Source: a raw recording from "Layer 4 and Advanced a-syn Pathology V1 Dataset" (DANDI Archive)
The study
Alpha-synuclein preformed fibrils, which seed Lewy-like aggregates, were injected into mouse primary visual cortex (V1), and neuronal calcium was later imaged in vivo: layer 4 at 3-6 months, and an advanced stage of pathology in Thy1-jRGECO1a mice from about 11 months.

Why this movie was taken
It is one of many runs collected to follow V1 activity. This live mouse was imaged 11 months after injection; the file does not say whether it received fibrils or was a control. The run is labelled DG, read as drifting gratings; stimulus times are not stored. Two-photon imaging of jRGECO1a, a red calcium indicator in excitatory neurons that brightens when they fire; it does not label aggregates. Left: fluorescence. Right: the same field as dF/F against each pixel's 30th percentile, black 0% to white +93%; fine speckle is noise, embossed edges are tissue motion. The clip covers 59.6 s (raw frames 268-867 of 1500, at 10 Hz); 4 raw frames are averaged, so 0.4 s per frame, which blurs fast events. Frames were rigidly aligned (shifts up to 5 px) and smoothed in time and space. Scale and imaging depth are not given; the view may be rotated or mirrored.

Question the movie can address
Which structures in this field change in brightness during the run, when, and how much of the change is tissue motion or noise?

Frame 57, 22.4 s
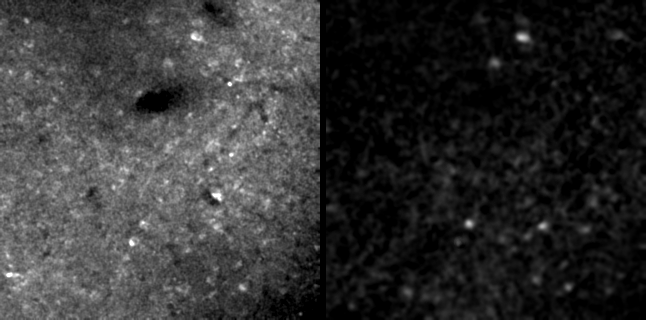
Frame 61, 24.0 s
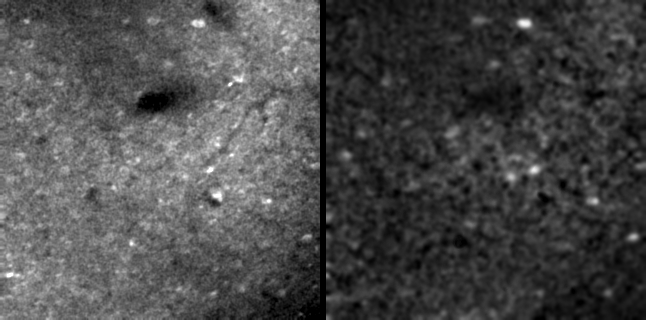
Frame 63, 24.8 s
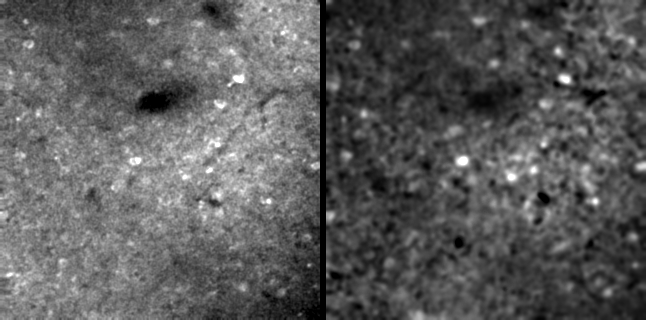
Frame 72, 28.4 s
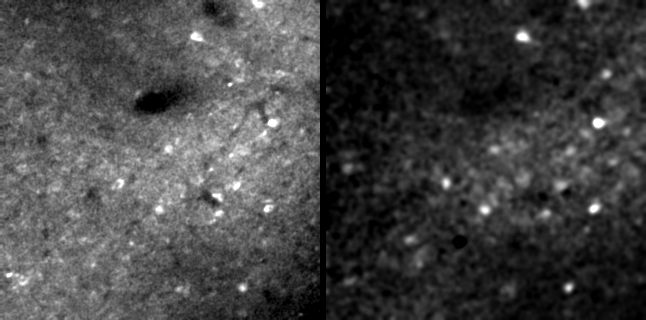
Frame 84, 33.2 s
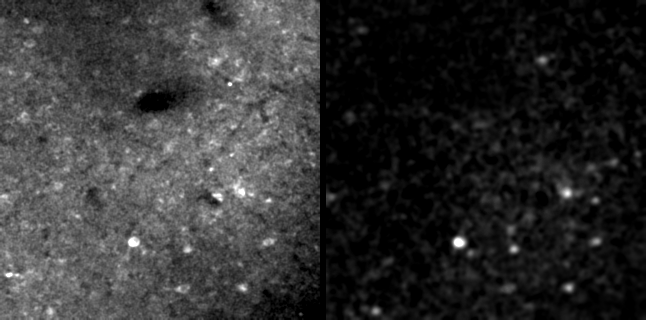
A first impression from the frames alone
The most active structure of the clip is silent, and partly below baseline, during the broad active state. Seen: the punctum is repeatedly high when neuropil is low (15-20, 33-36, 44-47 s) but is not active at 25.6-30.4 s, when neuropil and many cells are raised. Its hole is obvious at 25.2 s, nearly absent at 27.2 s and deep again at 28.4-30.4 s, although fine structure was returning; a simple return from displacement should fill it steadily. Its baseline is a 30th percentile from a cell that is often active, so a hole can mean lower calcium than usual. Inference: this cell may be suppressed when the local population is active, or may prefer a different grating. Known: running and arousal raise activity in many V1 principal cells, so an opposite response would be informative. One active episode cannot establish anticorrelation.

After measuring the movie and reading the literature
Cell's "dark hole" reflects its reference level
A very active nerve cell looked darker than its baseline while its neighbours were busy, but it was never below its own earlier resting level: the reference level was set too high by its later firing, and tissue movement dimmed the picture further; whether busy neighbours damp it is not settled.

The checks that would settle whether this cell is suppressed by the active state, namely running, pupil, stimulus times and the other 900 raw frames, cannot be run here. What follows concerns one cell in one window, plus one other recording of that cell.

The structure is a neuron: a ring-shaped cell body with a small granule that stays visible when the cell is quiet. jRGECO1a is known to accumulate in lysosomes in Thy1 lines; that this granule is such material is untested.

The contrast is partly real. The cell fires strongly at 15-20, 33-36 and 44-47 s with dim neuropil, and is much weaker at 25.6-30.4 s, when neuropil and about 16 of 74 ROIs are raised. The hole deepens twice, as described.

"Below baseline" fails. The cell is quiet for about 13 s and then becomes active, so its 30th percentile is above its resting level. Under that baseline 8 of 15 window frames are low, but so are 24 of 24 quiet frames at 3-12.5 s. No window frame (0 of 15) is below the quiet minimum, or below a 5th or 10th percentile baseline. There is even a modest event at 25.6-27.2 s. The excerpt, through its baseline, can produce the hole; averaging and smoothing cannot.

Movement contributes. Field brightness tracks a depth coordinate (r = 0.84). At 28.4-28.8 s, when the hole deepens again, 34 of 45 static puncta dim, though the 5 near the cell dim little (median -0.02). Focus is not everything: the cell is bright at 32.4 s with fine structure nearly halved.

Suppression is neither shown nor excluded. Against it: raw coupling does not beat circular shifts (p = 0.17-0.22; 0.14-0.16 given depth), and in a companion run of the same mouse (registration 0.84) the same cell follows the field (+0.47 to +0.50 raw, -0.13 net of neuropil). For it: the cell is the most negative of 74 ROIs; after 14 s it is active in 33% of high-neuropil frames against 79% of low ones; it is strong in only 2 of 6 high-neuropil episodes, one being the end of the same episode and one begun beforehand, and dips in 2 others, which are also focus changes. Net-of-neuropil correlation is -0.41 to -0.51, but biased. I give suppression 15%.

Neurons opposed to the population on slow time scales, including V1 cells opposed to arousal, are already described, and axial motion is a known confound. Nothing new remains: a baseline and focus effect around a cell that may simply be weakly coupled.

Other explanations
1. Weakly coupled cell with its own timing, about 60%; compatible with the best explanation. For: low coupling rank in the companion run too (5/39 and 7/39), cross-run stability r = 0.45-0.48 over 39 shared ROIs, silent for its first 12 s with low neuropil. Against: few independent episodes.
2. Suppressed by arousal or population activity, about 15%. For: most negative of 74 ROIs; strong in only 2 of 6 high-neuropil episodes and dips in 2 others; 33% against 79% active frames after 14 s; largest event of the companion run (10.4 s) at low field brightness. Against: fires in part of 2 of 6, shift p 0.14-0.22 on the raw signal, +0.5 raw in the companion run, 0 of 15 frames below its quiet minimum. The dips at 21.2 and 41.2 s are also the strongest focus changes, so cannot separate the two.
3. Different grating preference: not testable, as stimulus times are absent; no probability is supported.
4. Focus change alone makes the cell weak in the window, about 10%. For: field brightness follows the depth coordinate (r = 0.84) and the granule dims in excursions. Against: the cell is still 538 at 32.4 s, at one of the largest losses of fine structure.
5. Noise, under 3%.

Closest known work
Nearest, PMC6458908 (opened): on slow time scales about 30% of neurons in mouse prefrontal cortex prefer a phase nearer opposite to population rate; its discussion cites Vinck 2015 and Stringer for V1 cells coupled negatively as well as positively to arousal (those two not opened). Same: slow opposition to the population. Differs: spikes, longer recordings, pupil measured. Nothing is left as new.
PMC5030095 (opened): during visual stimulation 47% of excitatory V1 cells are significantly locomotion-responsive, so many are not. Differs: running measured.
PMC7318612 (opened): axial motion in mouse V1 imaging changes brightness and alters correlation with running. Same confound; differs: synaptic boutons.
PMC6181368 (opened): jRGECO1a accumulates in lysosomes in Thy1 lines; fits the granule.
PMC8643497 (opened): fibril-seeded mice, somatosensory cortex, hyperreactivity and higher pairwise correlation during whisking; no suppressed cells in the passages read.
Abstracts only: PMC13171287, PMC5883328.

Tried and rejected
- Own earlier claim corrected: "fires in two other high-neuropil periods". Counted as episodes it is 2 of 6, one of them the end of the same episode. The first reader's refutation criterion is therefore met only weakly.
- Neuropil-subtracted correlation as proof of suppression: rejected as biased; the raw signal gives p = 0.17-0.22.
- Depth-conditioned correlation: -0.22 to -0.24, p = 0.14-0.16.
- Similarity-conditioned, after 14 s, neuropil-subtracted: -0.58 to -0.62, rank 1-2 of 74. Goes against my reading; not taken as proof because the split was chosen after seeing the trace and rests on few episodes.
- Lagged correlation: shallow minimum (-0.26) at zero lag.
- Pure focus artefact: rejected, the cell is bright at 32.4 s.
- Granule as an independent depth gauge: limited, at the display ceiling in 72 of 150 frames, so static puncta elsewhere were used.
- Processing: averaging 4 frames and 1-2-1 smoothing act over about 1-2 s and cannot make a hole lasting several seconds; excerpting 600 of 1500 frames sets which frames define the baseline and can. Projection is not involved.
- Positive control: the same pipeline recovers this cell's events, 74 ROIs (median neuropil-subtracted coupling +0.44) and registration 0.84 against 0.10 elsewhere.

